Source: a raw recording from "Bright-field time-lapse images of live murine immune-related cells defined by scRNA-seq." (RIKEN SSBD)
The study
The depositors filmed single live mouse cells in bright field, then isolated each with an automated cell picker and assigned its type by single-cell RNA sequencing. One set covers three cell lines (T cell, leukemia, hematopoietic progenitor), apparently imaged as a mixture (inferred from the file name); another covers primary blood CD4+ T, CD8+ T and B cells.

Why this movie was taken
It is one of many recordings pairing a cell's appearance over time with its sequenced type; it was not chosen for any event. This cell was typed as the leukemia line. No treatment, stimulus or control is recorded; medium, temperature and substrate are unknown. Greyscale transmitted light, 20x objective, one focal plane; brightness is optical contrast and depends on focus, not a reporter. 30 frames, 1 min apart, 0 to 29 min. The field is 32 x 32 µm, enlarged 4x from 100 x 100 px (0.08 µm per pixel as shown), with fixed contrast. The crop appears re-centred on the cell in each frame (inferred), so travel across the dish cannot be read.

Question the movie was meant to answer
What do the outline, surface and internal texture of a single leukemia-line cell look like over 29 min, and do they change?

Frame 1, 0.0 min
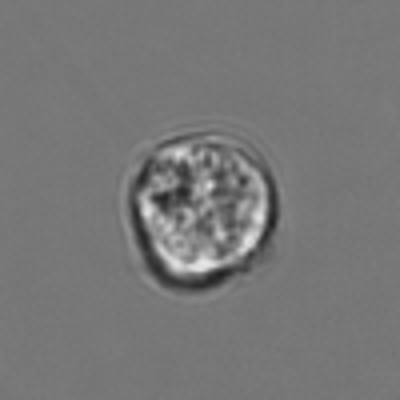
A leukemia-line cell like this one is a suspension-type blood cell, and its shape depends mainly on its cortex, a thin actomyosin mesh beneath the plasma membrane. Myosin II tension in that mesh pulls the cell toward a sphere against internal pressure, while local actin assembly, or brief detachment of membrane from cortex, can push out ruffles or blebs. Inside, a large nucleus usually fills much of a leukemic blast, with mitochondria, vesicles and other granules packed around it. Without any recorded stimulus, the movie asks how much of this outline and texture changes spontaneously over half an hour in a cell whose identity is known from its RNA.

The cell now appears intact and is rounded rather than spread, about 12 µm across, with a continuous, sharply refracting edge that suggests cortical tension is holding. It may not be free of attachments: a very faint pair of parallel lines runs in from the surroundings and meets its upper flank, on the side where a dark, mottled area lies inside. These could be membrane strands or a mark on the dish. A small, faint projection sits on the opposite lower margin, perhaps a ruffle, a small bleb or attached material. The interior is coarsely granular, and no nuclear boundary can be distinguished in this focal plane. One frame cannot show whether the cell is polarised, motile or where it is in its cycle.

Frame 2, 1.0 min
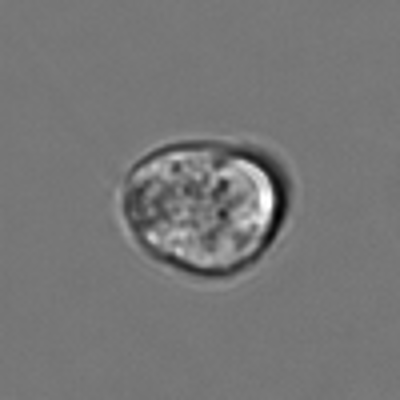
The cell has gone from nearly round to an egg shape within a minute, now about 13 by 11 µm, which fits either active reshaping by its cortex or a slightly flattened cell rolling to show another side. In the first case, actomyosin would tighten around the middle while the cortex yields at one end, pushing cytoplasm that way. The blunter end now has a strongly refracting rim with a smooth crescent inside it, and a small dark notch where that crescent meets the upper margin, perhaps a broad, low bulge of cortex or membrane. The opposite, narrower end has a fainter edge and more mottled cytoplasm.

Individual granules cannot be matched between the two frames, so rolling or a change in focal height remains possible and true polarity is unproven. The faint projection has gone from view; it may have retracted, detached or turned out of the focal plane. The edge remains continuous, with no sign of rupture.

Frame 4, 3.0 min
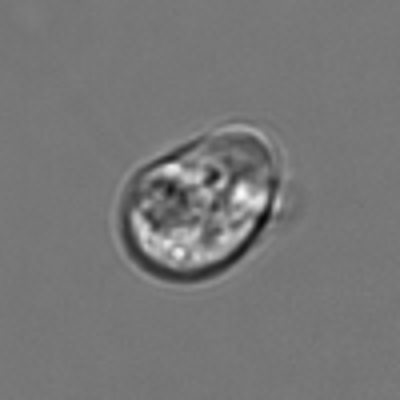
The cell's cortex is actively remodelling: its outline passes through an angular form with a thin peripheral fringe and a short spike, then settles into a smoother oval about 14 by 10 µm. Rolling of a fixed egg shape, left open earlier, cannot alone explain those passing corners and surface folds, although the cell may also have turned. One corner of the angular form has a very dark core under a pale rim and lies where the faint paired lines reach the cell, so that flank may be a distinct, attached pole. By 3 min it shows only as a dark, mottled area inside the same side of the body.

The cell now bulges elsewhere, well away from those lines, as a broad, smooth dome about 6 µm across that holds few granules, while coarse organelles stay behind in the body. This fits either a bleb, where cytosol fills membrane lifted from a weakened cortex, or a blunt pseudopod whose actin mesh excludes organelles. Blebs in other cells typically inflate within tens of seconds, so one-minute sampling cannot separate them, and the dome's paler rim may mean it lies at another height. Myosin contraction around the body probably supplies the pressure. The body's margin stays continuous, and a faint projection beside the dome could be a ruffle or debris.

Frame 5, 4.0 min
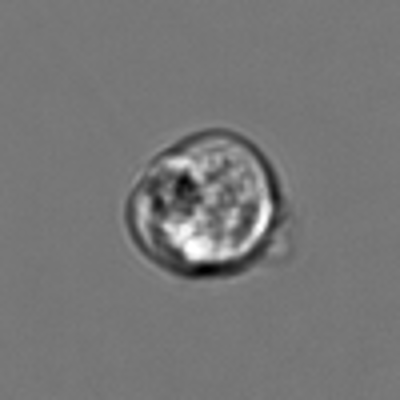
The cell has pulled its dome back in and rounded up to about 12 µm across within a minute, so the protrusion was short-lived rather than the start of stable elongation. A retracting bleb would do this: actin reassembles beneath the lifted membrane, then myosin II draws it back. A blunt pseudopod losing its actin support would look much the same. Where the clear dome stood, the cell now has a continuous, dark-edged margin with finely granular cytoplasm almost up to it. Organelles may have flowed in as the dome collapsed, but a turn or a focal shift could also change that rim and texture.

The opposite flank now has a shallow shoulder and a smoother, granule-poor strip along its lower edge, possibly a new low bulge. The faint projection remains beside the cell but lies further around the margin, favouring something attached, membrane or debris, and perhaps some rotation. The intact edge argues against lysis.

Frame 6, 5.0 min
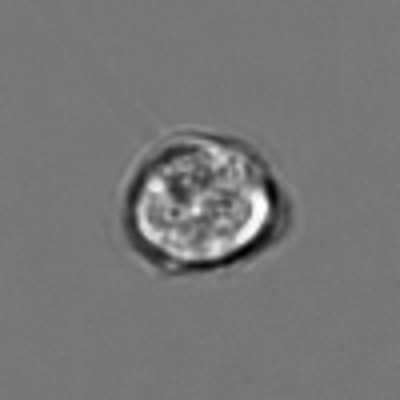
The cell keeps reshaping its surface, but in smaller, scattered deformations rather than one large dome. Its body is now a slightly flattened oval, about 12 by 11 µm, and the shoulder and granule-poor strip seen a minute ago are gone, so that possible bulge did not grow. Instead, a thin, clear margin separates the granular body from the outer edge along the upper flank, and a low, faint cap lies where the loose projection was. These could be shallow blebs or thin actin-rich folds, consistent with a cortex that yields at several places without holding one front. The cap fits snugly against the cell, so the projection may have been a membrane fold rather than the attached debris I considered.

The coarse clumps inside have given way to more even granularity. Organelles may have redistributed as the cell reshaped, but turning or refocusing could do the same and could also exaggerate the pale margin. The cell still looks intact.

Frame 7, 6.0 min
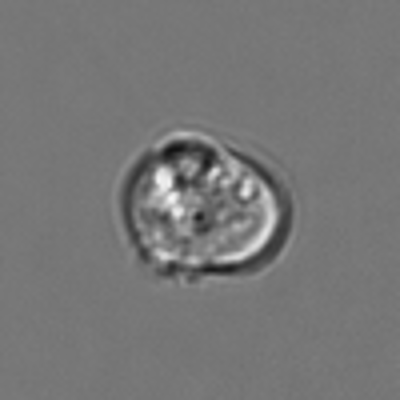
The cell now shows one distinct bulge at its upper margin, about 5 µm wide and 1 to 2 µm high, pinched where it meets the body on either side. The clear margin and dark crescent seen there a minute ago probably marked the same structure. It has a dark core under a pale rim, like the corner at 2 min, and it sits where the faint paired lines reach the cell. It may therefore be an attached pole of the cell coming into profile, rather than a fresh outgrowth. A sharp neck also fits a bleb confined by intact cortex around a weak patch, but granular material lies just beneath, and a bleb would not need to form where the lines end.

The cell has also widened to about 13 µm, and the low cap on the adjacent flank has become a broad, smooth crescent along that side, perhaps a granule-free bulge or a thin fold of membrane. Small, ragged projections on the lower margin, on the far side from the bulge, could be short actin-rich folds or attached debris. Inside, larger bright granules now stand out in a short chain; they may have clustered, or turning and refocusing may have revealed them.

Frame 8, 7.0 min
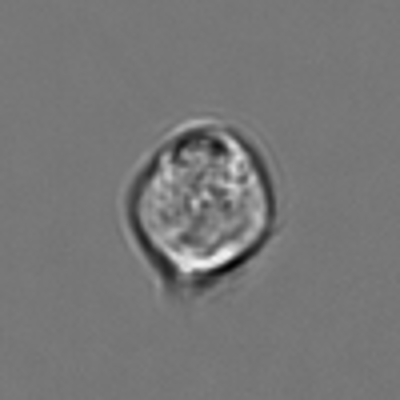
The cell has drawn in its sides and lengthened along the line through its upper bulge, which suggests its cortex is briefly organised around one axis. It has narrowed from about 13 to 12 µm across, and the broad crescent on its flank has shrunk to a thin rim. The bulge has lost its pinched neck and become a blunt, tapered end, but its dark arc and pale rim remain, and the faint paired lines still run to it. That makes a passing bleb less likely than a lasting pole with granular material close behind it.

Almost opposite, the body narrows to a corner with a faint tail about 2 µm long, where the ragged projections were. If the lines mark a trailing or anchored side, this tuft lies at the other end and could be a small ruffling front; it could also be a tether to the dish, membrane gathered at a contracting rear, or debris. One frame does not settle which end leads. The bright granule chain has given way to finer texture, so a turn or focal shift may contribute, and lasting clustering is not supported.

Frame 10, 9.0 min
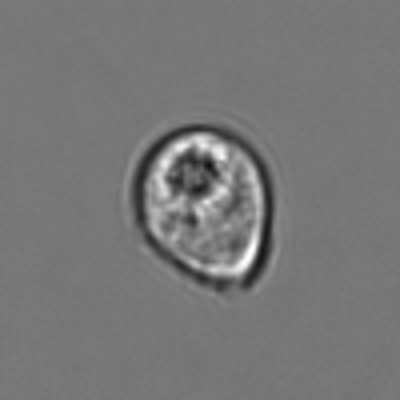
The cell has drawn its upper bulge into a smooth contour, rounding to about 12 µm before stretching into a teardrop, roughly 13 by 11 µm. The dark arc has been replaced by a closed ring, first about 3.5 µm and now a compact patch about 4 µm across, with bright granules around it, and it has moved inward from the margin to about 3 µm from the cell's centre. The faint paired lines still reach that side of the cell. The simplest reading is that the body has shifted or tilted over its dark-cored pole, which is now seen nearly end-on. A ruffle closing into a macropinosome is less likely, because the structure was already there as a bulge and its mottled centre is not a clear fluid-filled lumen. A nuclear lobe or organelle cluster coming into focus is still possible.

Cortical tension probably tightened unevenly, drawing the body toward the tapered end. That end, with its faint remnant of a tail, now lies about 4 µm further along the lower margin while the dark pole barely shifts sideways. The tuft is therefore the mobile part of the surface, and simple in-plane rotation of the whole cell cannot explain the change.

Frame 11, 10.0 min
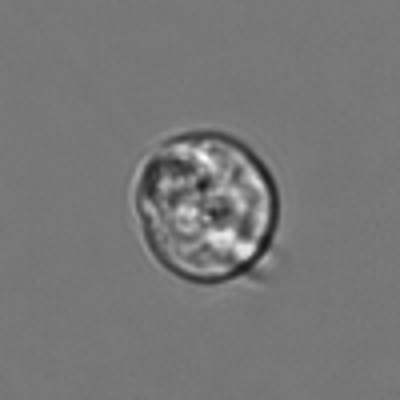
The cell has pulled its tapered end back into a rounded body, about 12 by 11.5 µm, as a cortex under tension would once the force or weakness that drew out the teardrop passes. The faint tail outlasts the taper as a small fan outside the smooth margin, near where the tip was. It may be a thin actin-rich fold or a retraction remnant, though attached debris is still possible.

On the opposite upper flank, the cell has a low, pale-edged bulge about 6 µm wide, with a small notch at its lower end and a dark core beneath. It lies on the side where the faint paired lines reach the cell, and the closed ring has gone as it appeared. The dark-cored pole has probably swung back toward the margin and is seen from the side again. Pole and fan again lie at opposite ends, as at 7 min, although the cell was rounder and the tuft elsewhere in between. Bright patches inside the tail's base and coarser texture throughout could be displaced organelles, but turning or refocusing could also reveal them.

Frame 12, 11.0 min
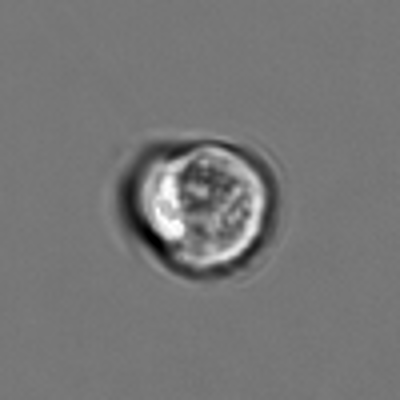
The cell has pushed out a broad side lobe, about 7 µm wide at its base, while the rest of the body stays rounded. Cortex yielding there, with myosin tension elsewhere supplying pressure, would push cytoplasm sideways this way, and shallow indentations at its base suggest firmer cortex around it. The lobe is probably not simply the low bulge of a minute ago grown larger: that one had a dark core and pale rim, whereas this one has an intensely bright core and a thick, dark rim and is centred further down the flank. It therefore sits at a different height, perhaps raised from the rest of the body. Its smooth outer part looks granule-poor, as in a bleb, but a blunt actin-supported lobe remains possible.

The dark, mottled area has meanwhile moved inward, near the cell's middle. The body's edge has broadened all around and gained a bright inner rim, so the whole body also sits at another height relative to the focal plane. The lobe's bright core may be light focused by its curved surface rather than gathered organelles, and the finer texture need not mean redistribution. The tail has gone from view, by retraction, turning or defocus. The margin remains continuous, with no sign of lysis.

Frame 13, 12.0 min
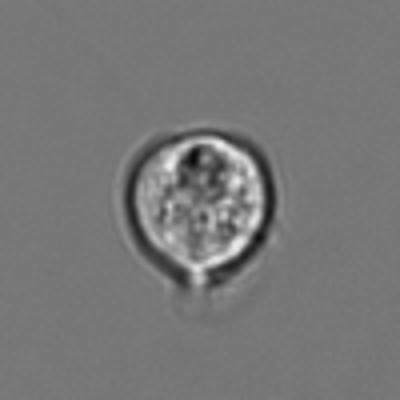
The cell has taken its side lobe back into the body within a minute and drawn the opposite lower margin out into a narrow stalk. Myosin tension in a reassembled cortex probably flattened the lobe: its notches and intense inner patch are gone, and that flank now curves smoothly within a body about 12 µm wide. The broad edge and bright inner rim persist, so a focal change alone is a weaker explanation, though the cell may also have turned.

The margin now tapers symmetrically into a stalk about 1 µm wide and 2 µm long, with a faint fan beyond. This could be the base of a thin ruffle, a membrane tether pulled from an adhesion, or a small contractile rear like a lymphocyte's uropod; attached debris is less likely given the tapering cortex. The tail lost from view a minute ago may only have turned or defocused.

Opposite the stalk lies the dark, rounded area again, back in line with the faint paired lines that reach the upper flank. This is the third time, after 7 and 10 min, that the dark pole and a tuft have faced each other across the cell. The recurrence favours a lasting axis with the dark structure at its attached end, although the tuft's end moves about and travel cannot be read.

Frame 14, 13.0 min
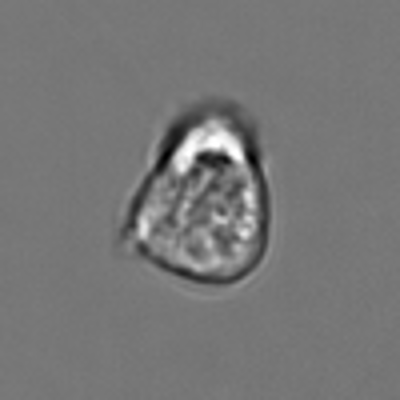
The cell has pushed its upper end out into a tapered cap, becoming a rounded triangle about 14 µm long and 11 µm across. Granules stop at a dark arc, and the bright region beyond, about 6 µm wide, looks granule-poor. Pressure-driven cytosol could fill a broad bleb this way, or an actin mesh could exclude organelles. The cap's outer edge is blurred while the body's edge is thin and crisp, so the cap probably sits at another height and its brightness is partly lensing. In this it resembles the side lobe at 11 min, not the dark-cored, pale-rimmed pole seen at 6 and 10 min.

The dark area seen at 12 min has not turned into the cap: a dark arc still marks it just beneath, at nearly the same distance from the cell's centre, and the faint paired lines run in beside the cap's shoulder. The cap may have risen over the pole or beside it. The lower margin has smoothed over where the stalk was, and a small frayed tail now marks a side corner about 6 µm away. If it is the same structure, it shifted while the dark pole barely did, so simple in-plane rotation does not explain both; the surface opposite the pole is what moves.

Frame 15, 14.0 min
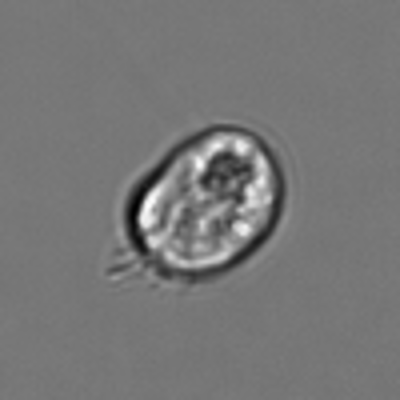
The cell has taken its upper cap back into a smooth oval, about 13.5 by 10.5 µm, and its tail now marks the end of the long axis opposite a broad, blunt end. Reassembled cortex probably flattened the cap within the minute, as in earlier cycles, while tension drew the body along this new axis.

The tail has resolved into two or three thin, nearly parallel strands up to about 4 µm long, with small fragments along the nearby margin. Such strands could be fine actin spikes and small ruffles, or retraction fibres, membrane left tethered to the dish as the body pulls away; loose debris seems less likely. Focus may have sharpened them, so they need not be new.

The dark structure is again a mottled patch about 4 µm across, ringed by bright granules, near the blunt end and opposite the strands. The faint paired lines still come in at the same angle, and if continued under the body they pass within about 2 µm of the patch. This fits a pole lying beneath or within the outline, with the body displaced over it, better than a passing bulge; a nuclear lobe or organelle cluster cannot be excluded. Front and rear remain unproven.

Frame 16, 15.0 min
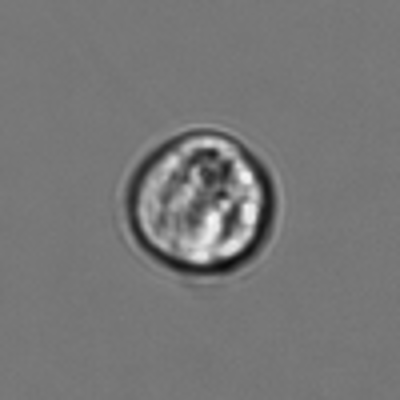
The cell has rounded up from its oval to about 12 µm across within a minute, pulling in its long axis as a cortex under tension would once the load or uneven contraction behind it eased. Its projected area falls by roughly a tenth, which fits a body becoming taller as it rounds, or an oval cell tipping toward the viewer, and does not by itself mean that volume was lost.

The strands have gone from the margin, leaving only a faint smudge beyond the lower edge. They may have been reabsorbed, or turned or moved out of focus; fibres firmly anchored to the dish would be less likely to disappear so quickly. The thicker, darker edge suggests that the body now lies further from the focal plane.

The dark patch persists but looks more broken up, and has moved slightly inward. It still lies within about 2 µm of the line continued from the faint paired strands, which have kept their bearing while the body changed shape around them. That favours one attached pole over which the body leans. A nuclear lobe or organelle cluster remains possible, and the slight shoulder above it could be a low bulge.

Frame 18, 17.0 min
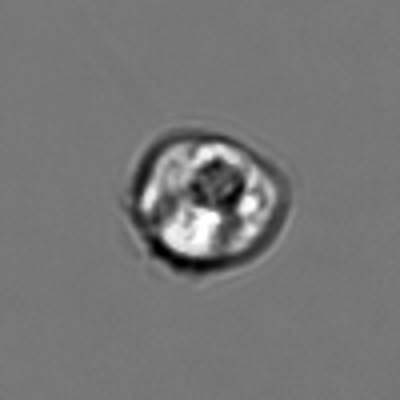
The cell first rounds up fully, then its cortex yields unevenly again, leaving a lopsided oval about 12.5 by 11.5 µm with a blunt corner on one flank. The shoulder seen at 15 min flattened in the first minute, so the low bulge I suspected there did not grow. The corner's broad, soft edge suggests a new low bulge, perhaps at a different height.

A faint fan appeared beside that flank at 16 min. By 17 min it has gone from view, while the nearly opposite lower margin is ragged, with short, fine strands. The cell may therefore make and withdraw several small folds or actin spikes, rather than carry one lasting tail, although a tumble out of the focal plane could also move a single tail across.

The dark patch, scattered at 16 min, is again compact and sharp, about 4 µm across, and now lies less than 2 µm from the cell's centre. The body's edge is at its broadest in these minutes, so patch and edge are probably at different heights. Since the faint paired lines still point at the patch, the body may be standing over its attached pole, seen end-on. A nuclear lobe or organelle cluster moving through focus could look similar, but would not explain why the patch stays on the lines.

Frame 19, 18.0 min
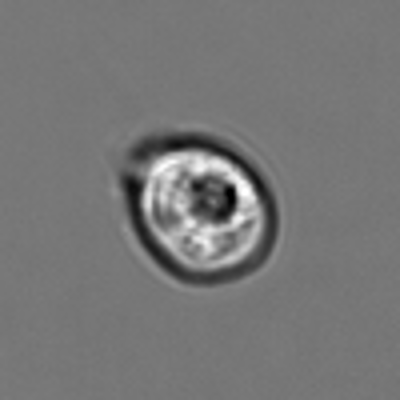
The cell has pulled in its blunt flank corner and drawn the opposite side into a taper, becoming a teardrop about 14 by 10.5 µm. Uneven cortical contraction probably gathers cortex and membrane toward this tip, as in the earlier stretched phases. The ragged lower margin is now smooth, and a faint fan lies beyond the new corner; its strands may have been swept there or a new tuft may have formed.

At the tip, a pale gap about 1 to 2 µm wide interrupts the dark rim between two flared lips. An intact inner border and retained granular contents argue against rupture, so this is more likely a short neck or membrane fold at another height. Unlike most earlier tufts, this one lies on the same side as the faint paired lines, so it could also involve the attachment itself.

The dark patch keeps its roughly 4 µm size, shifts only about 1 µm and still lies on the continuation of those lines, now beyond the cell's centre. The body appears to have been carried across its attached pole, so that the pole shows through it. The large bright area beside it has given way to finer texture, but the thicker edge and bright inner rim mean refocusing may explain this.

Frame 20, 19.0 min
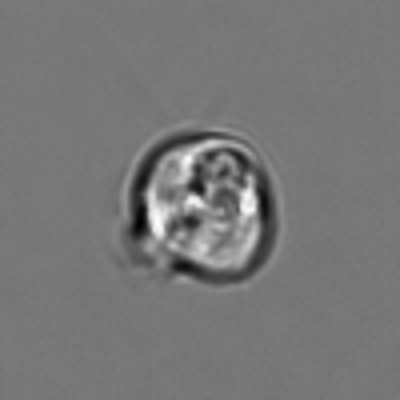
The cell has pulled its teardrop back toward a round body, about 12 µm across, while a short, frayed stub now projects from the lower flank, roughly 7 µm along the margin from the previous tip. The dark rim again breaks at its base, and the adjoining margin dips inward, so this may be the same neck or membrane fold, now seen more from the side, or a new tuft. A neck could persist as the body rounds, with cortical tension narrowing its base. The inner border looks continuous and granular contents remain, again arguing against rupture.

The compact dark patch has become an arched, mottled area just beneath the upper flank, under a smooth, granule-poor band. It has moved out toward the margin but remains within about 1 µm of the line continued from the faint paired strands, whose bearing has not changed. The body therefore seems to be swivelling back across an attached pole, uncovering it, rather than tumbling freely with its contents. Stub and arch shift by unequal amounts, so the surface also reshapes independently of that pole. A low bulge forming over the arch is still possible.

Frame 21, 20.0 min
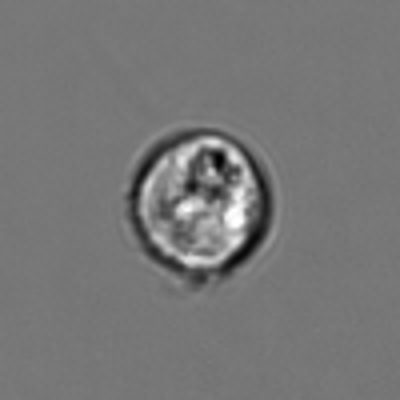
The cell has rounded further, to about 11.5 µm across, while its frayed stub has shortened to a dark knob about 1.5 µm wide. Cortical tension probably smoothed the dip beside the stub and drew much of the stub in. The outer rim still breaks at the knob's base, but the inner border remains continuous, so the neck or membrane fold seems to persist without rupture.

The knob sits about 5 µm along the lower margin from the stub's previous position, yet the two brightest interior patches and the dark area opposite have shifted only about 1 µm. If these are the same structures, the whole cell did not rotate in plane; flowing cortex may instead have carried the neck along the surface, or a new one may have formed.

The arch is again a compact, mottled patch beneath a smooth margin, so no bulge grew there. It stays within about 1 µm of the line continued from the faint strands, which supports one fixed, attached pole seen through the body. It lies opposite the knob, as it lay opposite the tufts at 7, 10, 12 and 14 min, so the axis keeps returning even though individual tufts last only a minute or so.

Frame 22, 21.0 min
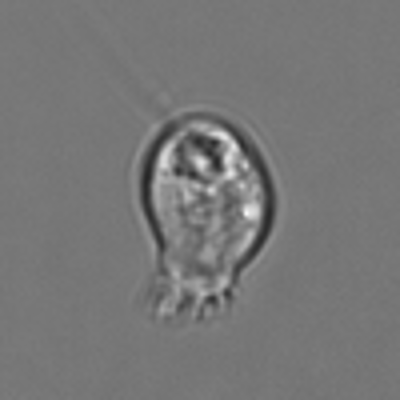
The cell has opened its small knob into a broad, fringed end within a minute, stretching from a round body to a flask about 14 by 10.5 µm. A neck about 6 µm wide has formed around the knob's site, so the structure did not withdraw but probably re-expanded there. Ragged fingers about 2 to 3 µm long spread from it, and the dark rim thins at its base, suggesting a flatter region. An actin-rich ruffling front would spread this fast, with finely textured cytoplasm following into the neck; retraction fibres left by a withdrawing edge are less likely, since this end has just advanced from the body.

The smooth opposite end carries the dark, mottled patch, still about 4 µm across, and the faint paired lines now run plainly up to that end. Front and attached pole are therefore at opposite ends in one clear view. In polarised T cells, F-actin-rich ruffles likewise form at the front and a contracted uropod at the rear (PMC3619129), so the smooth end is probably the rear. Travel cannot be read here, so direction is inferred from shape alone. The cell retains its contents, with no sign of rupture at the frayed end.

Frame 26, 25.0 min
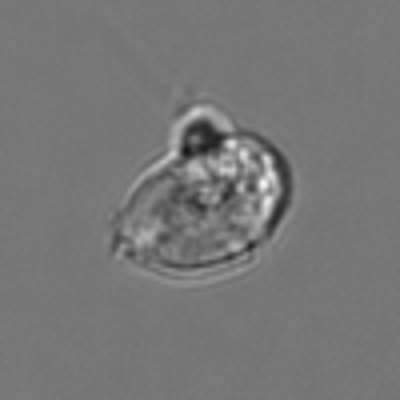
The cell has withdrawn its fringed end, rounded up by 23 min, then stretched again to about 15 by 10 µm with a new ragged tip. Meanwhile its dark pole has moved out of the body's outline. The patch met the margin under a pale rim at 22 min, lay beneath a tapering cap at 23 min, and is now a dark-cored knob about 4 µm wide with a pinched base. It looks like the bulges at 6 and 10 min, and the faint paired lines have reached this same side since the start, so I read it as one lasting pole coming into profile, perhaps also lengthening, rather than a new protrusion.

A pole that persists while other lobes collapse within about a minute fits a uropod, whose contracted shape in T cells depends partly on myosin II (PMC3619129). Its pale rim against the body's dark edge suggests that the two were at different heights. By 25 min much of the body's edge has thinned, so the body has probably come closer to the focal plane.

Coarse granules now gather on the knob's side, while finer cytoplasm fills the ragged end, favouring that end as an actin-rich front. The knob sits on a flank, however, and the lines could still be membrane strands or a mark on the dish, so direction remains unproven.

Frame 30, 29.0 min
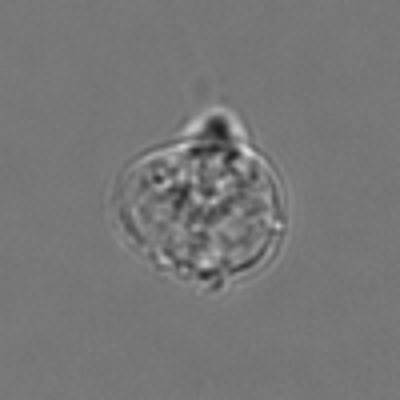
The cell has kept its knob as one stable pole while repeatedly making and withdrawing protrusions from the opposite half. A looped fold about 6 µm wide spread there at 26 min, collapsed to short spikes by 27 min, was replaced by a flared corner on the other side by 28 min, and is now a few stubs on a body about 13 by 11 µm. This turnover fits actin-rich ruffling, with branched actin driving folds that fail to adhere.

The knob broadened into a tapered end, flattened at 27 min, then re-formed as a cone, which suits contractile cortex in a uropod better than a bleb. The faint lines kept one bearing until 26 min, then swung by about 20° with the knob still at their end, and a dark bead about 1 µm wide now sits on them just beyond it. A mark on the dish would neither swing nor carry a bead, so trailing membrane strands are more likely. I therefore read most of the ragged tufts as front-like, though travel cannot be checked.

Over 29 min the cell stayed intact but continually changed shape around what looks like one persistent, tethered pole. What changed late on is probably how plainly that polarity shows, as the body settled nearer the focal plane and uncovered the knob; texture changes remain confounded by focus.

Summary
A suspension-type blood cell holds its shape through an actomyosin cortex: myosin tension rounds it, while local actin assembly or cortical weakness pushes the surface out. Without any recorded stimulus, this leukemia-line cell cycled between the two, around what looks like one persistent pole. Very faint paired lines reach the same side of the cell throughout, and a dark-cored structure, about 4 µm across, nearly always lies on or near their continuation: at the margin (2, 6, 10 min), inside the outline (14–20 min), and as a knob in profile (22–29 min). The rest of the surface is mobile. The cell pushed out a dome (3 min), a side lobe (11 min) and a cap (13 min), each gone within a minute, and made tails, a narrow stalk (12 min), fine strands (14 min) and a broad fringed end (21 min), mostly opposite the pole. Between these it rounded up to about 12 µm. The pole is probably uropod-like and the tufts front-like. The cell stayed intact.

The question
The movie answers this partly. Outline and surface clearly change: the cell goes from nearly round (0 min) to ragged (6 min), stalked (12 min), teardrop-shaped (18 min), fringed (21 min) and knobbed (29 min), about 11 to 16 µm long. Many changes take only a minute, comparable with bleb retraction in other cells (1–2 min, PMC4632591). Under this the polarity appears steady; the late knob is probably the same pole uncovered, not a new structure. The interior is granular throughout, from coarse clumps (0 min) to a compact dark patch (18 min) to finer mottling (29 min). Whether organelles truly moved is unclear, because the edge contrast shows that the body's height relative to focus changed. Re-centring hides migration, and one cell cannot show what is typical. Of three other cells of this line from the same data set, two carry a lasting knob with trailing lines and ruffle on the other side; the third shows no such knob.

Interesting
1. The body seems to swivel and tilt over a tethered pole. The lines keep their bearing for 26 min while the cell's centre shifts across them by several micrometres and the dark structure follows the lines; 11 min is the clear exception. Confidence is moderate. Fast 3D imaging of membrane with uncropped tracking would test it.

2. The lines swing by about 20° after 26 min and carry a bead beyond the knob, suggesting membrane strands trailing from a uropod rather than a mark on the dish. Confidence is moderate for strands, low for the uropod's identity. Labels for membrane, phospho-ERM and nucleus would separate uropod, bleb and nuclear lobe; myosin inhibition should relax a contractile neck.

3. A narrow break in the dark rim appears at 18, 19 and 20 min, each time several micrometres further along the margin, and a fringed end opens at the last site by 21 min. One neck may travel with flowing cortex and then prime a protrusion, or new tufts may form in turn; a focus effect is possible. Confidence is low. Imaging every few seconds with membrane and actin labels would show whether one becomes the other.

